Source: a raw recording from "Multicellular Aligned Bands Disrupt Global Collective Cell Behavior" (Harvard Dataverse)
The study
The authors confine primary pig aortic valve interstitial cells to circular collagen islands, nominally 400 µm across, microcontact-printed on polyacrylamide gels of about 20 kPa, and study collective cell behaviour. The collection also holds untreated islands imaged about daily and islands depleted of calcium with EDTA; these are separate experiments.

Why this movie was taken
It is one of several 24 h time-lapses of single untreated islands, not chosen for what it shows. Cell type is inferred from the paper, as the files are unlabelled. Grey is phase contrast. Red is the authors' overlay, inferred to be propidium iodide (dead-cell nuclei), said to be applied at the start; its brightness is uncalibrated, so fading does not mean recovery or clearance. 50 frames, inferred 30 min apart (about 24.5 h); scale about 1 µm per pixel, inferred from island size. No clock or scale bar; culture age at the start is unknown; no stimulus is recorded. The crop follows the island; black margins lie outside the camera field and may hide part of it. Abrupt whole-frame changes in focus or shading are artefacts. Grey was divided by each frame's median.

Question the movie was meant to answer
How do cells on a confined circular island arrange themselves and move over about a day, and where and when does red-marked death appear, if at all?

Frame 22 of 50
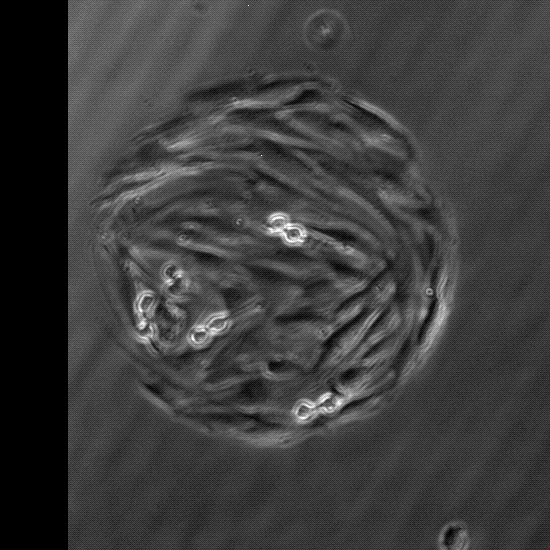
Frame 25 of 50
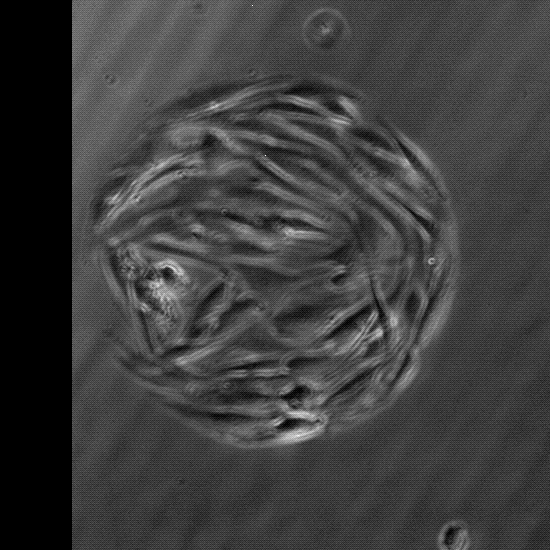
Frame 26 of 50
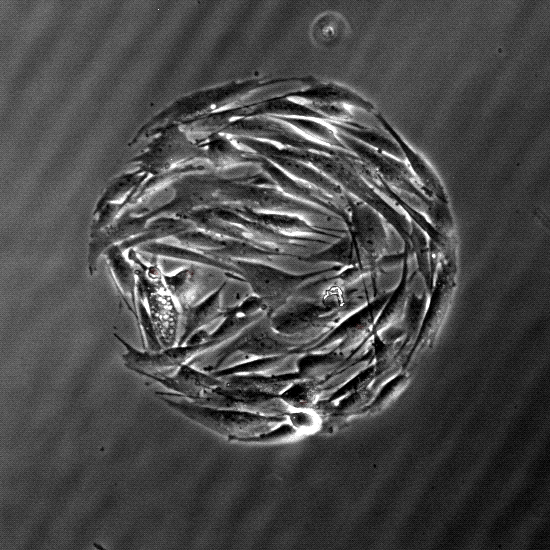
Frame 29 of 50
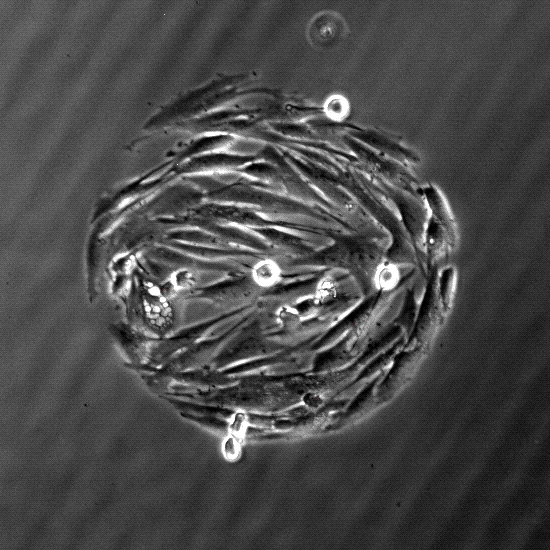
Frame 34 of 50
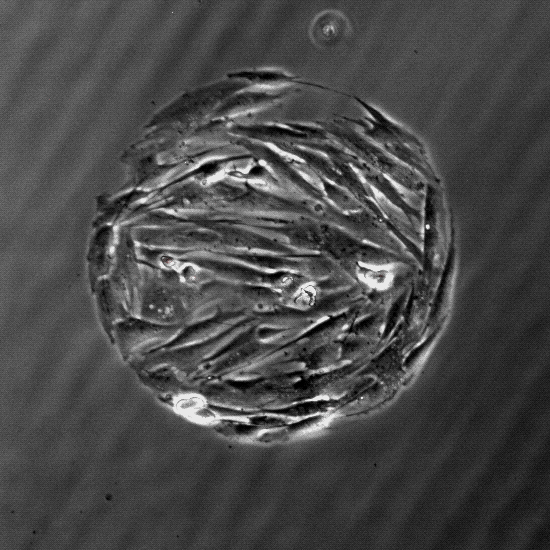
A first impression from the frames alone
A possible unrecorded handling step between frames 25 and 26, followed by clustered rounding and rim retraction. Several things change together at frame 26. A body on the gel below and right of the island, fixed relative to it from frame 1 to 25, is gone. The black margin that had widened slowly also vanishes, as if the stage was reset. Focus sharpens and dye signal returns. The ring-like mark above the island stays, so the crop still shows the same place. Refocusing alone would not remove a long-settled body, so a medium change, jolt or acquisition restart is a plausible inference. Within about 0.5-2 h, cells round at the upper interior, rim, centre, lower margin and right convergence, and the upper-left edge draws in. Fresh serum, cooling or shear can change contractility and adhesion, so this phase may be a response rather than spontaneous behaviour. It could equally be coincidence, since a lower-margin cell was already thickening at frame 25. The 30 min spacing across this gap is also uncertain.

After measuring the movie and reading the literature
Mid-movie jump is probably a restart, not biology
Halfway through the movie the recording was refocused and probably restarted, a jump seen in all four islands examined; the cell rounding and edge gaps that follow in this island are within the range seen at other times, and no rise in rounding appears in the other three.

The tests that would settle the cause cannot be run: there are no timestamps, stage coordinates or laboratory notes, and the source paper could not be opened. What can be tested is whether the step is real, shared, and followed by unusual cell behaviour.

The step is real. Between frames 25 and 26 focus triples, the black margin resets, red returns, and a body fixed beside the island for 25 frames is gone although the ring mark above has not moved. Refocusing or cropping is unlikely to explain the missing body.

The step is shared. Focus jumps and red returns at exactly frame 26, the midpoint, in 4 of 4 movies. In the 3 sisters focus also starts high at frame 1 and decays, as at a run start; in this movie that decay is slight. Two joined runs is therefore an inference, though a strong one. Cell patterns match across the step better than the movie's average in 4 of 4 (ranks 2, 16, 10 and 1 of 49), so a long unrecorded gap is unlikely. The split between two recordings, not anything in the tissue, produces the whole-frame changes.

A medium change is weakly supported. For it: the lost body, and the largest transient of island 2-2, a fibre, at frame 26. Against it: both static loose objects in island 7-2 stay in place, and debris passes at many other times. Only one sister had objects suited to this test.

A cell response is not supported, but not excluded in this one island. About six cells are round at frame 28, the highest count by one, with about five at frame 12 and four at frames 22 and 33; counting was by eye and not blind, and sharper focus favours the later half. The upper rim loses up to 37 points of occupancy from frame 25 to 29, among the ten largest falls of 360 overlapping windows, but falls of 67, 61 and 43 points occur elsewhere in this movie with no step, and part of this one begins at frame 24. Rounding rises in 0 of 3 sisters and falls in two. Several round cells become pairs, which fits mitotic rounding, but without a DNA label that cause is inferred.

The finding is best treated as an acquisition artefact. In these four movies, dye brightness, sharpness and focus-dependent counts should not be compared across frame 25/26. The claim extends no further than these four movies.

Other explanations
1. Medium exchange or jolt causing rounding and retraction (about 8-10%). For: the long-settled body vanishes; a fibre and a floating body appear at frame 26 in 2-2 and 7-2; rounding and rim fall in the main island are high in its own range. Against: both static loose objects in 7-2 stay (rod match 0.98-0.99, left-edge round object 0.85-0.89 in frames 26-31); debris passes at many other times; rounding rises in 0 of 3 sisters; part of the rim fall starts at frame 24.
2. Restart with a small disturbance that freed one body without affecting cells (about 25%; a variant of the best explanation). Neither shown nor excluded.
3. A long unrecorded gap (under 5%). Against: correlations in 4 of 4, assuming steady cell speed.
4. Better focus making round cells easier to see after frame 26 (partial contributor, likely). It biases comparison of the two halves in favour of a rise, yet bursts are visible even in the blurred half.
5. Division wave triggered by fresh serum (under 3%). Rounding within about 0-1.5 h is too early for entry from G1 (established knowledge).

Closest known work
PMC7423972 (The Mechanics of Mitotic Cell Rounding), opened, passages: nearest known. Same: adherent cells lose adhesion, round and stay tethered at mitosis, matching round cells that become pairs here. Differs: a review, no valve cells, islands or recording step. Nothing biological remains as new.
PMC5088226, opened, passages: smooth muscle cells contract and round after serum. Differs: freshly isolated cells; serum addition is unproven here.
PMC8912726, opened, passages: flow and medium replacement affect cell-cycle entry of fibroblasts. Differs: days of flow and later cell-cycle readout, not rounding in minutes.
PMC10778193 (same laboratory, valve-cell spheroids), opened, passages: apoptosis and calcification; no recording step in the passages read.
PMC4696517, not opened, abstract only: mitotic rounding against epithelial confinement.
PMC10334361 (source paper): tried, not available.

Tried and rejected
Bright-pixel area as a rounding count: depends on focus and saturation; used only within frames 26-50.
Pixel-grid texture as a sign of new camera settings: noisy, inconsistent.
Background specks as a sign of stirring: confounded by focus.
Transient bodies outside the island: frame 26 has 2 (608 px) in the main movie, against 1113 px at frame 21, 1224 at 38 and 1522 at 45. In 2-2, however, frame 26 holds the largest transient of the movie (564 px), which favours disturbance; 12-2 has none at 26; 7-2 output was cut off.
Upper-left mass of 12-2 as a wash-off control: match 0.85 at frame 26, but it shifts and changes shape before and after (0.32-0.86 in frames 20-24, 0.17-0.71 in 27-31), so dropped as a static object. The 2-2 top mark looks like the printed edge, not a loose body.
Earlier rim script gave no output; replaced. Occupancy is texture-based and normalised per frame, so comparison across the focus step is approximate.
Not possible: timestamps, stage coordinates, blind counting, an undisturbed control.

